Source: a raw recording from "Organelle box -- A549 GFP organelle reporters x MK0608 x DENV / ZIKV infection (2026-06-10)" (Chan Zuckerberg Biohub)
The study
Live A549 human lung adenocarcinoma cells carrying a GFP organelle marker and an mCherry virus reporter are imaged with or without dengue or Zika virus, and with MK-0608, an inhibitor of viral genome replication, or its solvent DMSO.

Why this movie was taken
It is one of several fields of the uninfected, 30 µM MK-0608 condition, a control for the infected and DMSO wells; it was not chosen for what it shows. Top left: GFP-G3BP1 (stress granule marker), maximum projection that may not span the cells' whole depth. Top right: label-free phase, one plane. Bottom left: mCherry pAL40, the dengue infection sensor; from general knowledge, such sensors are anchored in the endoplasmic reticulum and enter the nucleus once cut by the viral protease. Bottom right: merge, GFP green, mCherry magenta. Spinning-disk confocal; four frames at 0, 6, 12 and 18 h after the first; 0.352 µm per pixel. Contrast is fixed, gamma 0.7, and bright parts can saturate. Bleaching, drift and focus are uncorrected. Cells can move, divide or detach unseen between frames.

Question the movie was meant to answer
Without virus but with the drug, how are G3BP1 and the sensor distributed in the cells, and does either change over 18 h?

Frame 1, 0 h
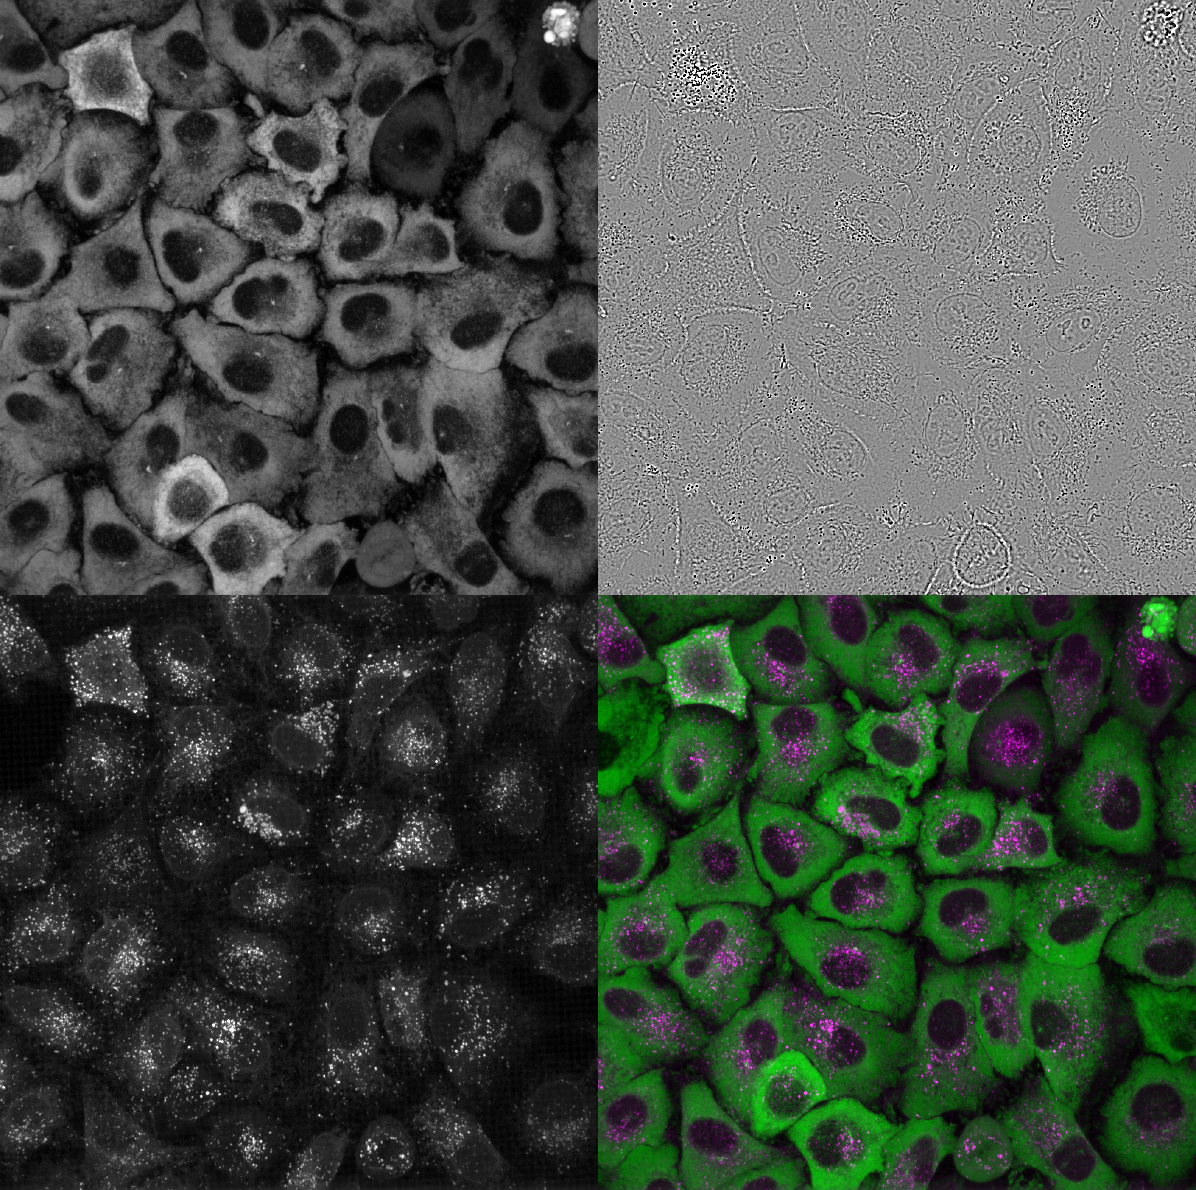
These A549 cells form a nearly confluent epithelial sheet without virus, so the field tests what the drug and the reporters do on their own. G3BP1 is an RNA-binding protein. From other work, it stays dispersed in the cytoplasm while translation runs, and when stress stalls initiation and releases mRNA from polysomes, it condenses with that mRNA into stress granules. MK-0608 is a nucleoside analogue aimed at the viral polymerase, which is absent here, and no viral protease should cut the sensor.

The cells look unstressed: G3BP1 fills the cytoplasm, is largely excluded from nuclei, and varies in level between cells. About twenty of nearly fifty cells carry one or two small juxtanuclear specks. Uninfected cells in solvent alone carry them too, so they are probably a normal feature of these cells, perhaps at the centrosome, rather than stress granules.

Most of the sensor's bright signal sits in perinuclear puncta that G3BP1 does not share, probably lysosomes, where mCherry keeps its fluorescence (PMC3931630), though aggregates are possible. A faint cytoplasmic haze and nuclear rim are consistent with ER. Many nuclei also show as faint discs, typically about 1.4 times the surrounding haze. Solvent-treated uninfected cells start the same way, so this is the uncut baseline, either ER wrapped around the nucleus or a little leakage.

One round cell at the lower edge has G3BP1 throughout, no dark nucleus and a darker band across its middle, so it is probably in metaphase. A blebbed, intensely bright cell at the upper corner is probably dying. Some interphase nuclei are already lobed.

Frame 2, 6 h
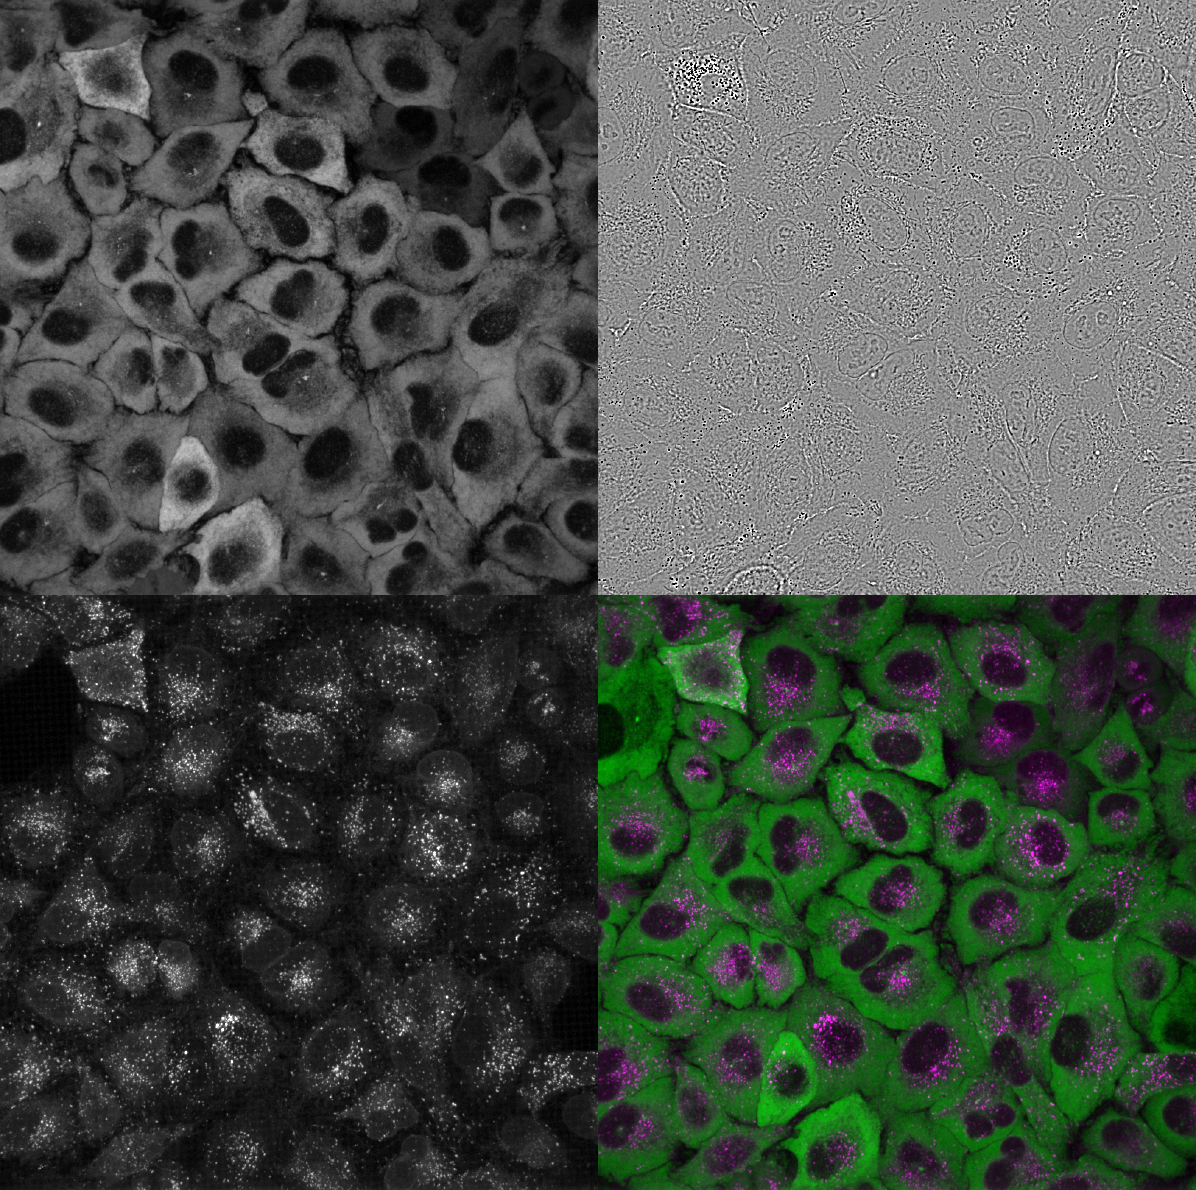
The sheet keeps proliferating with the drug present and shows no G3BP1 stress response. The sparsely labelled cell of the upper right has been replaced by two neighbours that are equally low in G3BP1, most simply daughters sharing its cytoplasm. Beside them, two small, rounded, low-G3BP1 cells now occupy the place of a second dim cell, and below the granular, bright cell of the opposite upper corner one large cell has given way to two small ones. The metaphase-like cell at the lower edge is gone, so it has probably divided; small cells with lobed nuclei lie at its site, but lobed nuclei were present before, so they do not identify its daughters. Another rounded cell with even G3BP1 at that edge is probably dividing now. Spreading and new cells have narrowed the gaps. The blebbed cell has gone, probably detached.

G3BP1 remains diffuse and mostly outside nuclei, with only isolated specks, so at this sampled time translation is probably not broadly stalled, though granules could have come and gone between frames. High-expressing cells are still bright, so the variation seems stable.

The sensor still sits in perinuclear puncta, and nuclei stay faint, about 1.5 times their surroundings. In dengue-infected solvent-treated cells at the same time point, many nuclei already stand several-fold above theirs, so this field shows no sign of cleavage. Division argues against acute toxicity.

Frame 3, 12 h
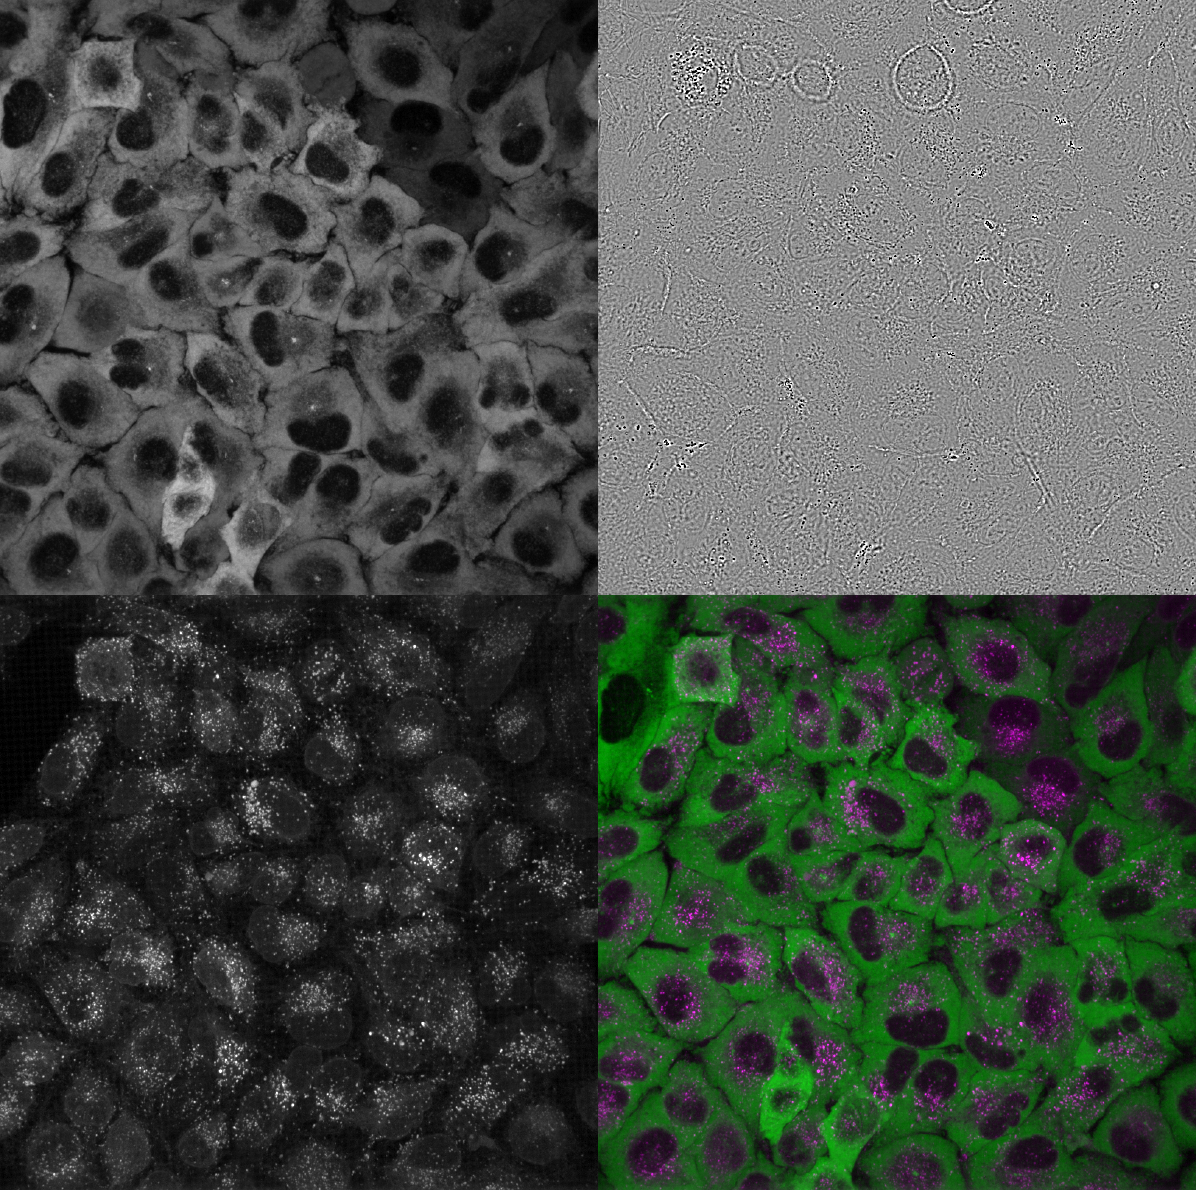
The sheet goes on dividing and packing tighter with the drug present, still with no G3BP1 stress response. Division is caught directly along the upper edge: two small rounded cells joined by a narrow bridge beside the granular cell, both with even G3BP1 and no dark nucleus, are probably daughters finishing cytokinesis, and a larger rounded cell nearby with no dark nucleus is probably in mitosis. Elsewhere two small, bright neighbours occupy the place of one high-expressing cell, and the larger bright cell next to it has probably become another such pair; daughters that inherit their mother's G3BP1 fit best. A row of small cells mid-field probably comes from recent divisions too. The low-G3BP1 pair remains equally low, supporting the sister reading.

Several cells hold one G3BP1 speck beside the nucleus, sometimes facing its indentation. One speck per cell suggests a centrosomal or aggregate site rather than stress granules; dengue-infected cells of this line at the same time point show what those look like, with dozens of bright scattered granules in some cells.

The sensor remains mostly in perinuclear puncta. The exception is the granular cell near the upper corner, present since the first frame and now smaller: its sensor is bright and diffuse, but its nucleus is still dimmer than its cytoplasm. That fits high expression in a compact cell, or poor health, rather than release of the sensor into the nucleus.

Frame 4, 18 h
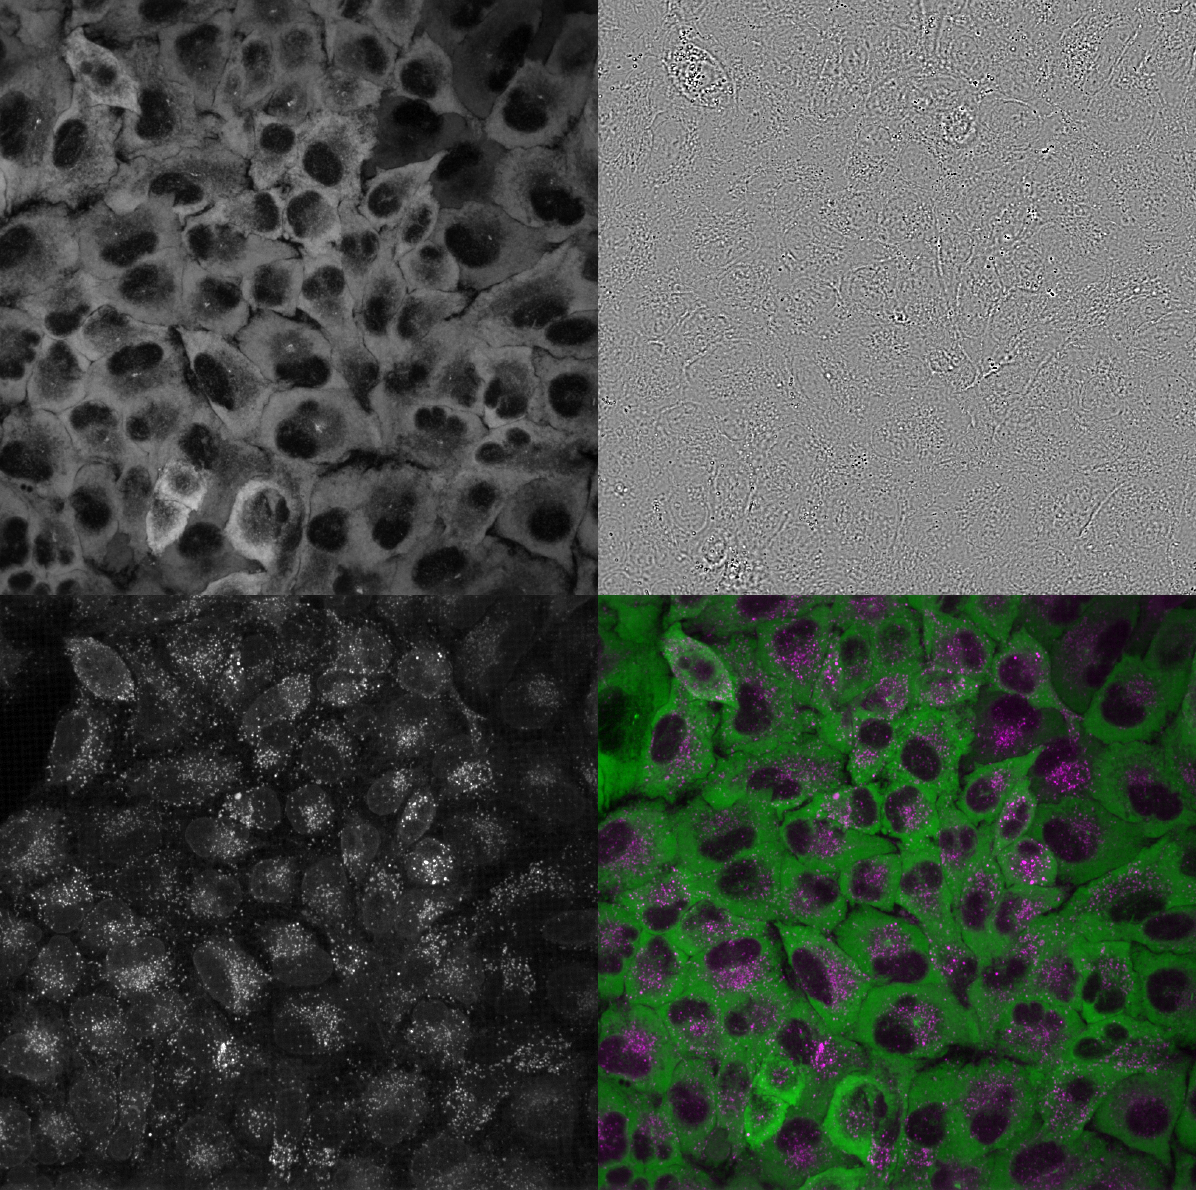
The drug-treated, uninfected sheet ends the 18 h crowded and without a stress granule response; by rough count it holds about 85 nuclei against nearly 50 at the start, which is close to one round of division. G3BP1 stays dispersed in the cytoplasm, arguing against sustained translation arrest at the sampled times. Two mid-field cells keep the same G3BP1 speck beside the nucleus, one facing a kidney-shaped nucleus. Such persistence, without any increase in bright spots, favours a stable centrosomal or aggregate body over stress granules.

The high-expressing sisters have spread to similar size and meet at a straight border, while the low-G3BP1 pair remains low. Small cells now lie near the site of the rounded upper-edge cell, probably including its daughters. A small cell near the lower edge has even G3BP1, no dark nucleus and blebbed phase outlines beside it, so it may be dividing or dying. Lobed and multiple nuclei remain common, but they are just as common in uninfected cells given solvent alone, so they look like a trait of this line rather than a drug effect.

The sensor remains mainly in perinuclear puncta, and nuclei are no brighter than before, whereas infected solvent-treated nuclei now exceed their surroundings more than tenfold. The granular cell has elongated and shrunk further rather than detached, so it is still viable enough to stay attached. Its sensor is bright and diffuse, yet its nucleus stays dimmer than its cytoplasm, so a nucleus-to-cytoplasm reading would not call it infected.

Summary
A549 cells translating normally keep G3BP1 dispersed in the cytoplasm; from other work, it condenses with stalled mRNA when stress blocks initiation. Related dengue sensors stay on the ER until the viral protease releases a nucleus-bound fluorescent protein (PMC9640912). Without virus, MK-0608 has no viral polymerase to inhibit.

At 0 h the sheet was nearly confluent. G3BP1 was diffuse, with one or two juxtanuclear specks in about twenty of nearly fifty cells, and the sensor's bright signal lay mostly in perinuclear puncta, probably lysosomes or aggregates. One cell was probably in metaphase. By 6 h, small paired cells and a low-G3BP1 pair in place of one low cell indicated division. At 12 h, two small high-G3BP1 cells replaced one bright cell, and near the upper edge a linked rounded pair was probably finishing cytokinesis beside another probable mitosis. By 18 h the sheet held roughly 85 nuclei, and the pairs still matched in G3BP1 level, as expected if daughters share their mother's protein. G3BP1 never formed scattered granules in the sampled frames. Some specks persisted, so centrosomal or aggregate bodies fit better than stress granules.

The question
In all four frames, G3BP1 is diffuse, cytoplasmic and mostly excluded from nuclei, differing in level between cells. The sensor is mainly punctate beside nuclei, with a weak ER-like haze. Neither redistributes over 18 h; cells mainly become smaller and more numerous. From 0 h onward many nuclei show a faint sensor disc, about 1.3 to 1.5 times the surrounding signal with no rise. Uninfected DMSO fields start at the same level, so this is a reporter baseline, from ER around the nucleus or slight leakage. A dengue-infected DMSO field shows what a response looks like: nuclear sensor more than tenfold above the surroundings from 12 h, and bright G3BP1 granules scattered through some cells. The movie therefore answers clearly for large changes. Brief granules between frames, small intensity changes and subtle slowing of growth remain open, the last because the DMSO fields were denser at the start.

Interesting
First, many cells have lobed or multiple small nuclei, already at 0 h. The two uninfected DMSO fields examined show at least as many, so a drug effect is not supported; chromosomal instability of the line or past faulty mitosis is more likely. A DNA label and frequent imaging would test this.

Second, a cell at the upper left edge has ordinary G3BP1 but almost no sensor at any time point. Similar sensor-negative patches appear in other uninfected wells, so part of the population has probably lost or silenced the sensor. In the infected DMSO field, a sensor-negative cell with two nuclei forms many G3BP1 granules while its nuclei stay dark, so such cells can read falsely negative, if those granules mark infection. mCherry sorting and viral antigen staining would test it.

Third, the granular cell near the upper left corner persists without visible division, shrinks from about 600 to 370 µm², and keeps a bright, diffuse sensor. Its nucleus stays dimmer than its cytoplasm, which argues against cleavage by a host protease and favours high expression in a compact cell. It may be arrested, senescent or lipid-loaded. Confidence is low with one cell; senescence and lipid stains and z-stacks would help.

